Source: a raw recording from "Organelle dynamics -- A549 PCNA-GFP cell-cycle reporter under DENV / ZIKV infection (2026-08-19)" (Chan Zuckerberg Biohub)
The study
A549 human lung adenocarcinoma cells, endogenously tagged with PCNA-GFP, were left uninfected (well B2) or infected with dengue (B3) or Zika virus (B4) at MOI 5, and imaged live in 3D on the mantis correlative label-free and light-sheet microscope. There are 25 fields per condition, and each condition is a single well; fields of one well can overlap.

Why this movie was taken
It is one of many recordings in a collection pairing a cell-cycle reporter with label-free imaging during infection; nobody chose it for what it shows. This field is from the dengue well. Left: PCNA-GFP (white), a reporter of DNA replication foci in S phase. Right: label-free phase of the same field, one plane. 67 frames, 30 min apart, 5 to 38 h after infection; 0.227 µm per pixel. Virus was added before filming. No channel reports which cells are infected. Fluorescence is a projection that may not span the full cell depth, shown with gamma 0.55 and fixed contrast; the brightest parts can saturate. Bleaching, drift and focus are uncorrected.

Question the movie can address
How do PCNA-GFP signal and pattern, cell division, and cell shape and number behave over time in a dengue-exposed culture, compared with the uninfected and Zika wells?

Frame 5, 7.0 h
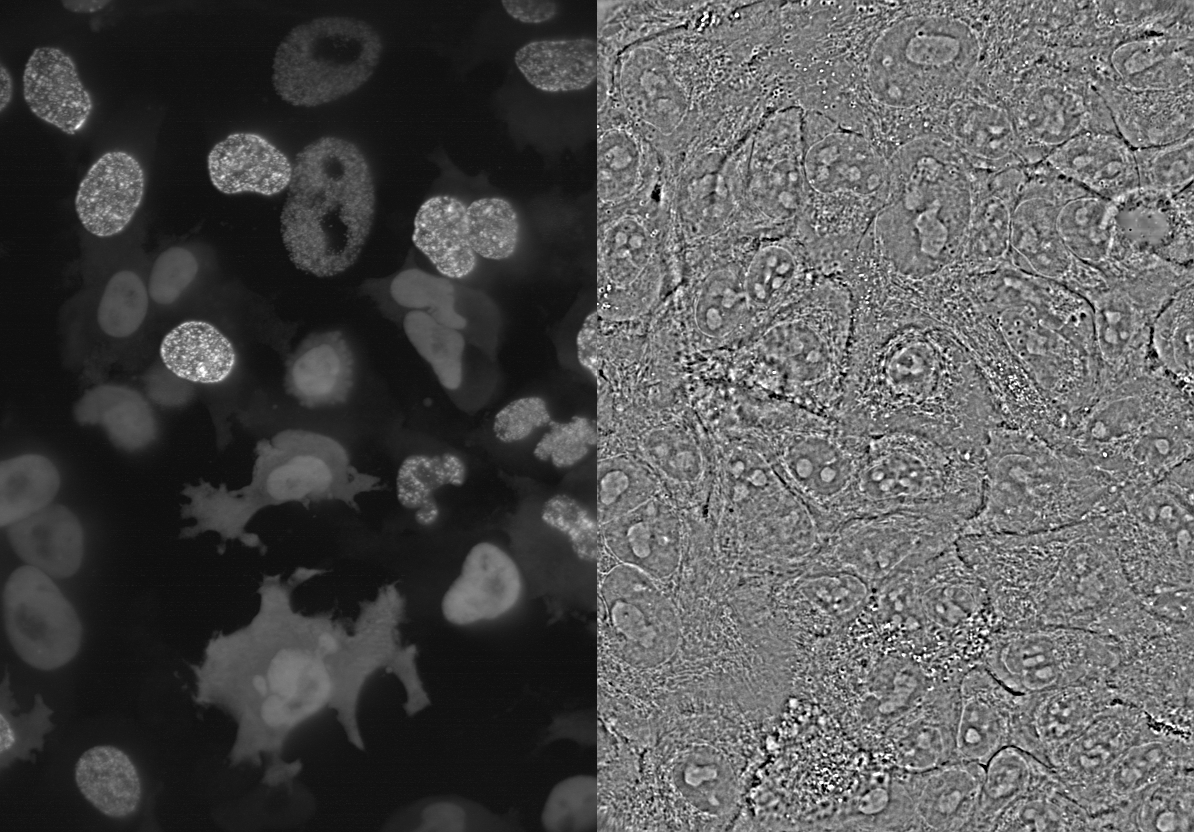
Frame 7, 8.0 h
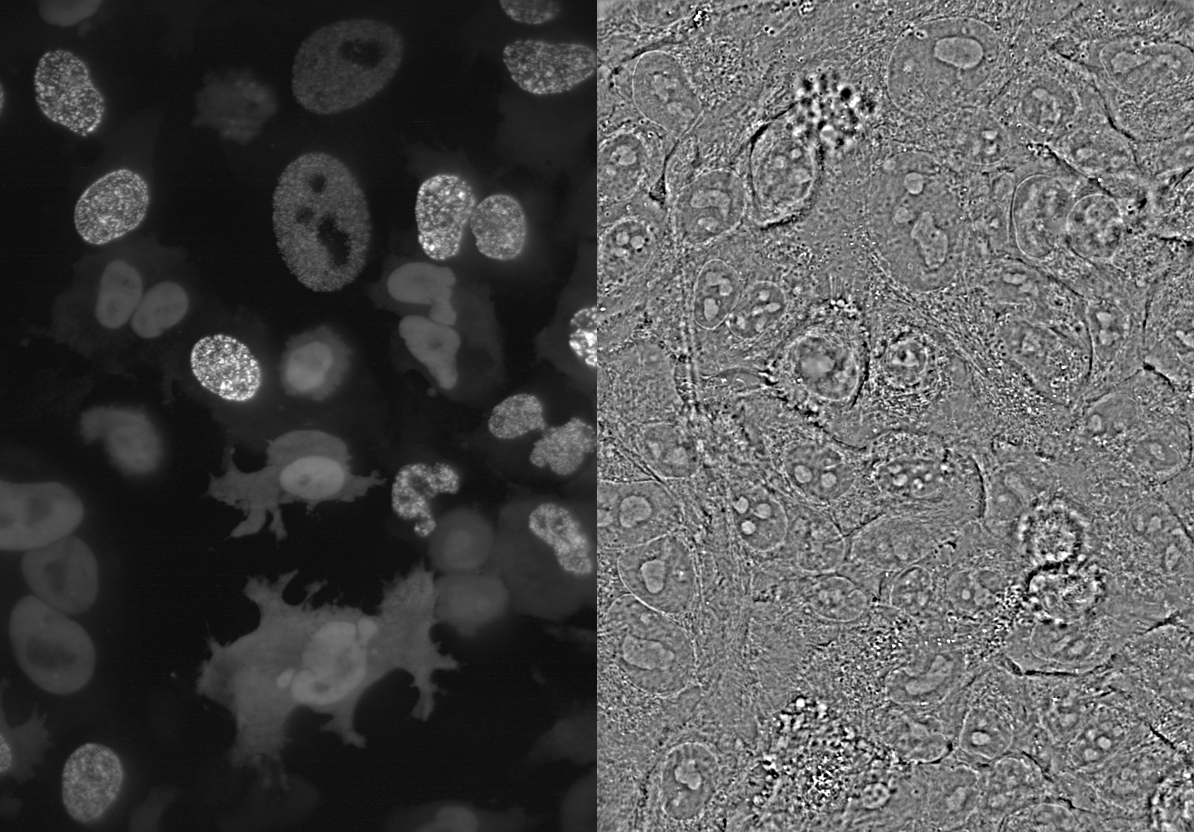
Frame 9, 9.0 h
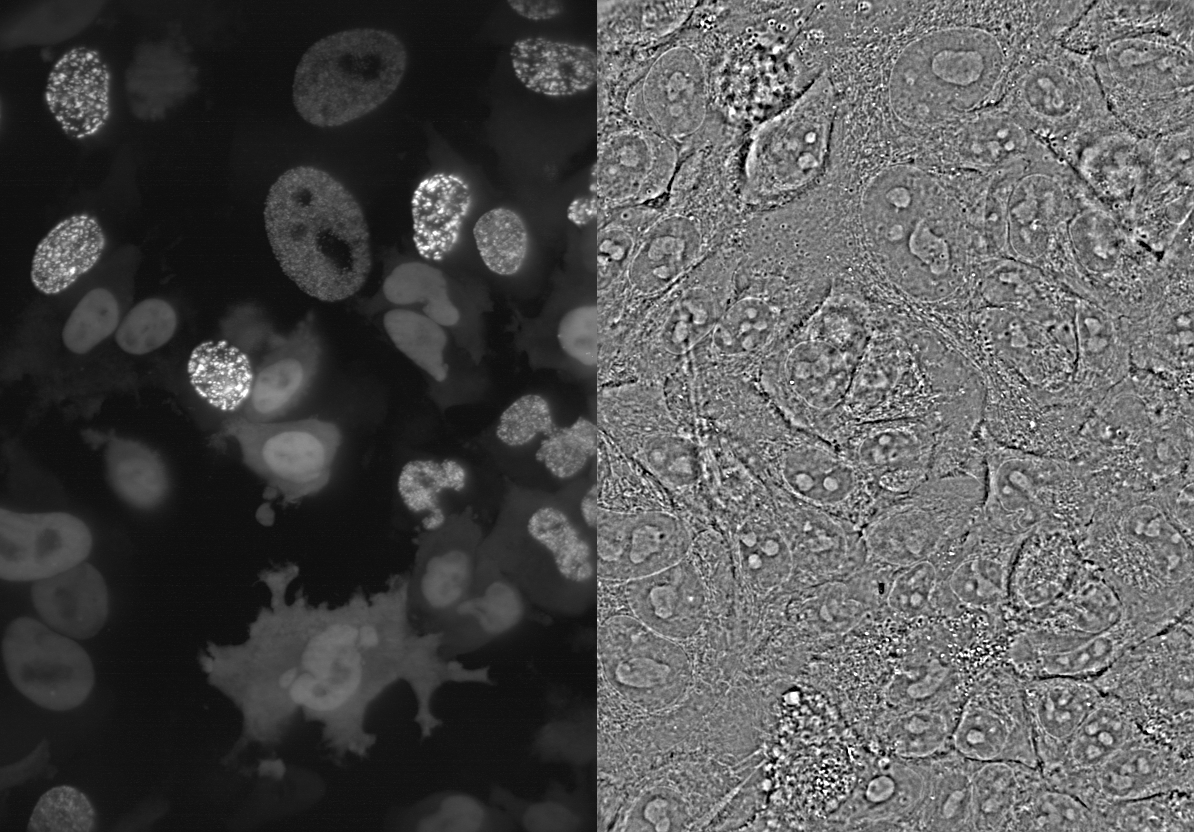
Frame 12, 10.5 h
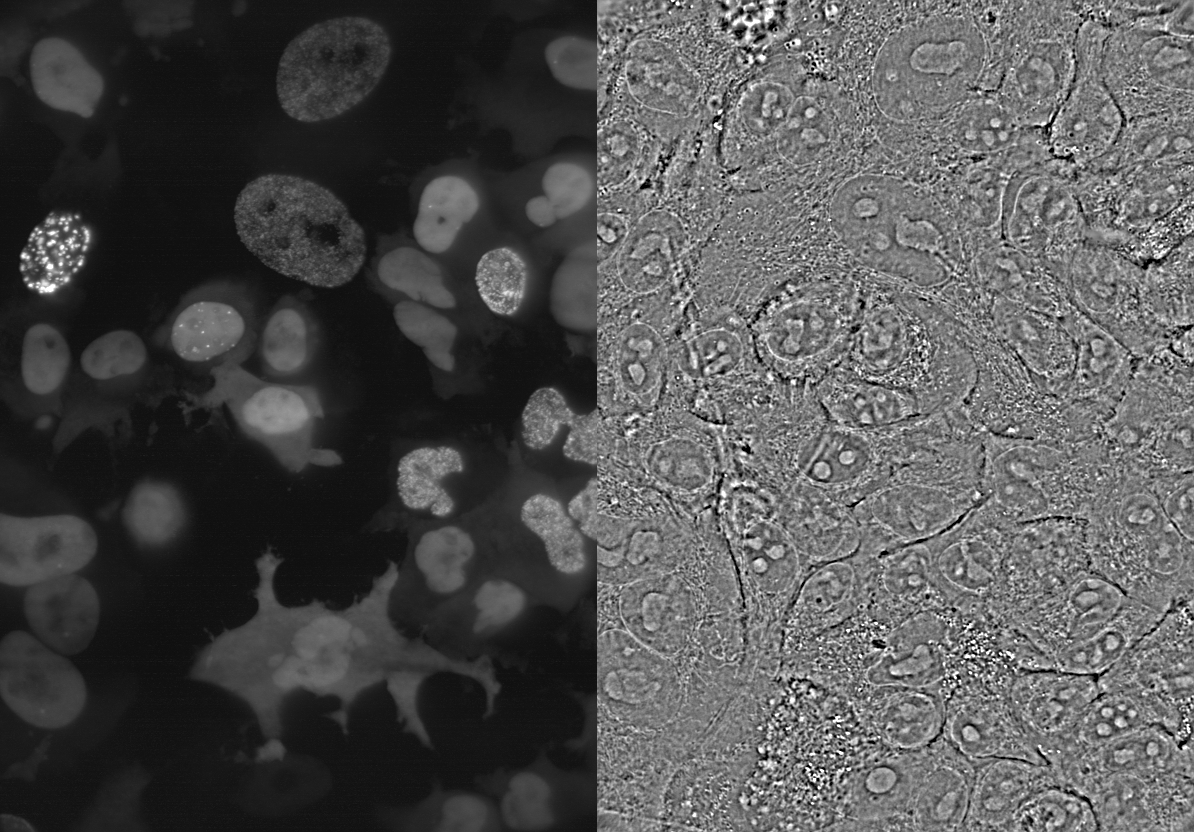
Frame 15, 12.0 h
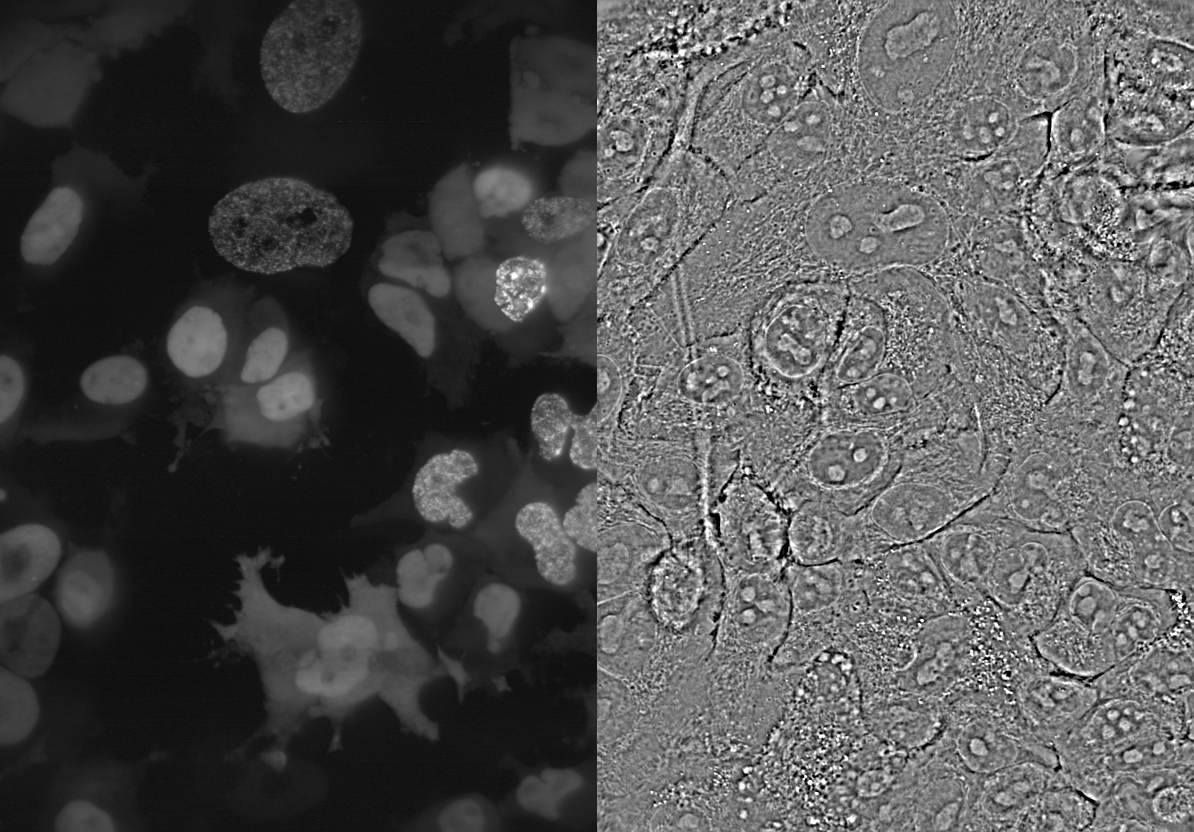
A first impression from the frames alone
S entry in four nuclei begins with patchy, bright PCNA loading and a shrunken or crumpled nucleus, which later re-expands into fine, even speckling. Seen: each nucleus is smooth, then within one to three frames carries bright foci on dark nucleoplasm while its outline narrows, scallops or crumples. Over the next hours it fills out and the speckles become finer and more even. The notes treated these as separate squeezed nuclei, but the same sequence recurs. Established: early S foci are usually numerous, fine and modest, with no expected nuclear shrinkage. Inference: entry into S (or abrupt PCNA loading) may coincide with loss of nuclear volume or free PCNA, through cytoskeletal squeezing, volume change, or replication stress and repair. The first case is at 6 h, so this may be a property of the line rather than of dengue.

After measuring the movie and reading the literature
Nuclear outline often dips when DNA copying starts
In 21 of 28 lung cancer cells measured, the visible outline of the nucleus got slightly smaller just as DNA copying began, with or without virus, but only a few nuclei crumpled, and a flat image cannot tell whether the nucleus really lost volume.

Two limits come first. The deciding test, 3D nuclear volume outlined by something other than PCNA, cannot be run on these projections. My first simple test, area after onset against no change, was not significant (p=0.08; hull 0.91).

A nucleus starting to copy its DNA is expected to keep growing. The first reader saw four nuclei in a dengue-exposed field that became coarsely speckled and crumpled, then filled out. All four do become speckled within three frames, and three visibly narrow or scallop. The C-shaped one was lobed beforehand and only fills out later. The claimed dark nucleoplasm is weak, and failed in two of the four.

I tracked nuclei in six movies and aligned S entries to the jump in texture. Projected area over the first three speckled frames was below its earlier value in 21 of 28 entries, median 0.961. Smooth and mid-S nuclei over equal windows grew 3-4%. A permissive outline (18 of 28) and a convex hull (17 of 28) weaken but keep the difference. Individually, only 5 of 28 fall outside the normal range, and 1 of 28 by hull. Crumpling is thus a tail of a small shift. Later area was larger in 26 of 27, not tested against ordinary growth.

This is not shown to be a dengue effect. Among uninfected and Zika cells 11 of 17 dip, and the groups do not differ (p=0.26), although the strongest cases are in the main movie and power is low. There was one Zika entry.

Could the imaging produce it? Possibly. A taller or tilted nucleus looks smaller in projection, and PCNA leaving the nuclear rim would pull in the outline. By eye, the label-free border follows the PCNA outline in three main-movie nuclei and one uninfected nucleus; that last one was already concave one frame before its foci. Pasting early-S texture into smooth nuclei did not shrink them, but does not test loss of label at the rim. The window was chosen after seeing the curve, the nulls excluded lobed nuclei, and cells share fields and single wells.

Seen: a small outline dip around S entry in most measured A549 cells. Untested: volume, squeezing, osmotic change and replication stress. The nearest paper opened reports gradual nuclear flattening in G1 (PMC6726894); PCNA focus progression is known. A brief dip at S onset was not found in eight searches. The archived 3D stacks could settle it.

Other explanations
1. Label artefact: PCNA leaves the free pool and peripheral late-replicating chromatin is unlabelled, so the outline recedes while the envelope stays. For: effect shrinks with permissive outline and hull; scallops look focus-limited. Against: pasting early-S texture into the same smooth masks gave +2.6% area (27 cases, 5th percentile 0.852), though this does not test missing label at the rim; phase border agrees in 4 nuclei by eye. Sole cause about 20-25%; a contributor likely.
2. Projection: the nucleus gets taller, tilts or leaves the projected depth at constant volume. Not testable on a projection; about 45%, and compatible with the 2D finding.
3. Squeezing by neighbours or vacuoles. For: the notched and triangular nuclei abut cells or granular cytoplasm. Against: dip also in uninfected fields. Probably sets severity; not measured.
4. Dengue or virus-induced replication stress. Against: no group difference (p=0.26), dip in uninfected/Zika cells. For: the strongest cases are in the main dengue movie, and power is low (11 v 17, no infection marker). About 5-10%.
5. Tagging or light damage: untestable; every cell has both.

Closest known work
Nearest: PMC6726894 (opened, passages): nuclei flatten during G1 before S in HeLa, MEF and MRC5, dependent on myosin II. Same: nuclear shape linked to G1/S. Differs: falling height through G1, not a dip in projected area around first foci. Left as new: the dip's timing at S entry in single live cells, if it is real in 3D.
PMC5464964 (opened, passages): endogenous mRuby-PCNA; PCNA rises at G1/S; PCNA and histone areas differ slightly, mainly in G1. Same: endogenous tag. Differs: no S-onset dip in the passages read; it warns that PCNA outlines can be biased.
PMC3447815 (opened, passages): HeLa PCNA chromobody in 4D; early S has steadily rising focus number and volume. Same: focus progression is known. Differs: no outline change in the passages read.
PMC10338514 (opened, passages): HeLa nuclear area grows through interphase, tension rises in S, inward fluctuations in late G2/prophase. Differs: synchronised, 3 h steps, no dip at S entry.
PMC13650492 (not opened, abstract opening only): crowding-related nuclear wrinkles in MCF10A.
Eight searches found no report of transient contraction at S onset; titles and abstracts only.

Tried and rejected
Dengue-specific effect: not supported (p=0.26). Texture bias: not supported by the synthetic test (+2.6%). Ordinary fluctuation: the events differ from smooth and speckled nulls.
Against my reading: area against no change, frames +1 to +3, gave Wilcoxon p=0.08, permissive 0.30, hull 0.91. With that window the area still differed from nulls (p=5e-4 and 1e-6), but permissive and hull nulls were run only for the later-chosen window 0 to +2. Uninfected/Zika hull: 9/17 below 1, p=0.03, weak.
Exclusions: a clump and a dying cell after the montage; main frame 32 and 0128 frame 36 for jumping outlines. The latter two rose (1.43, 1.22), so dropping them favours the finding. Three entries the detector missed were added by hand, two of them named by the reader, which also favours it.
A check crashed and was repeated as a check. Not run: rim-label simulation, shape-matched null, blinded outlines in phase, 3D volume.

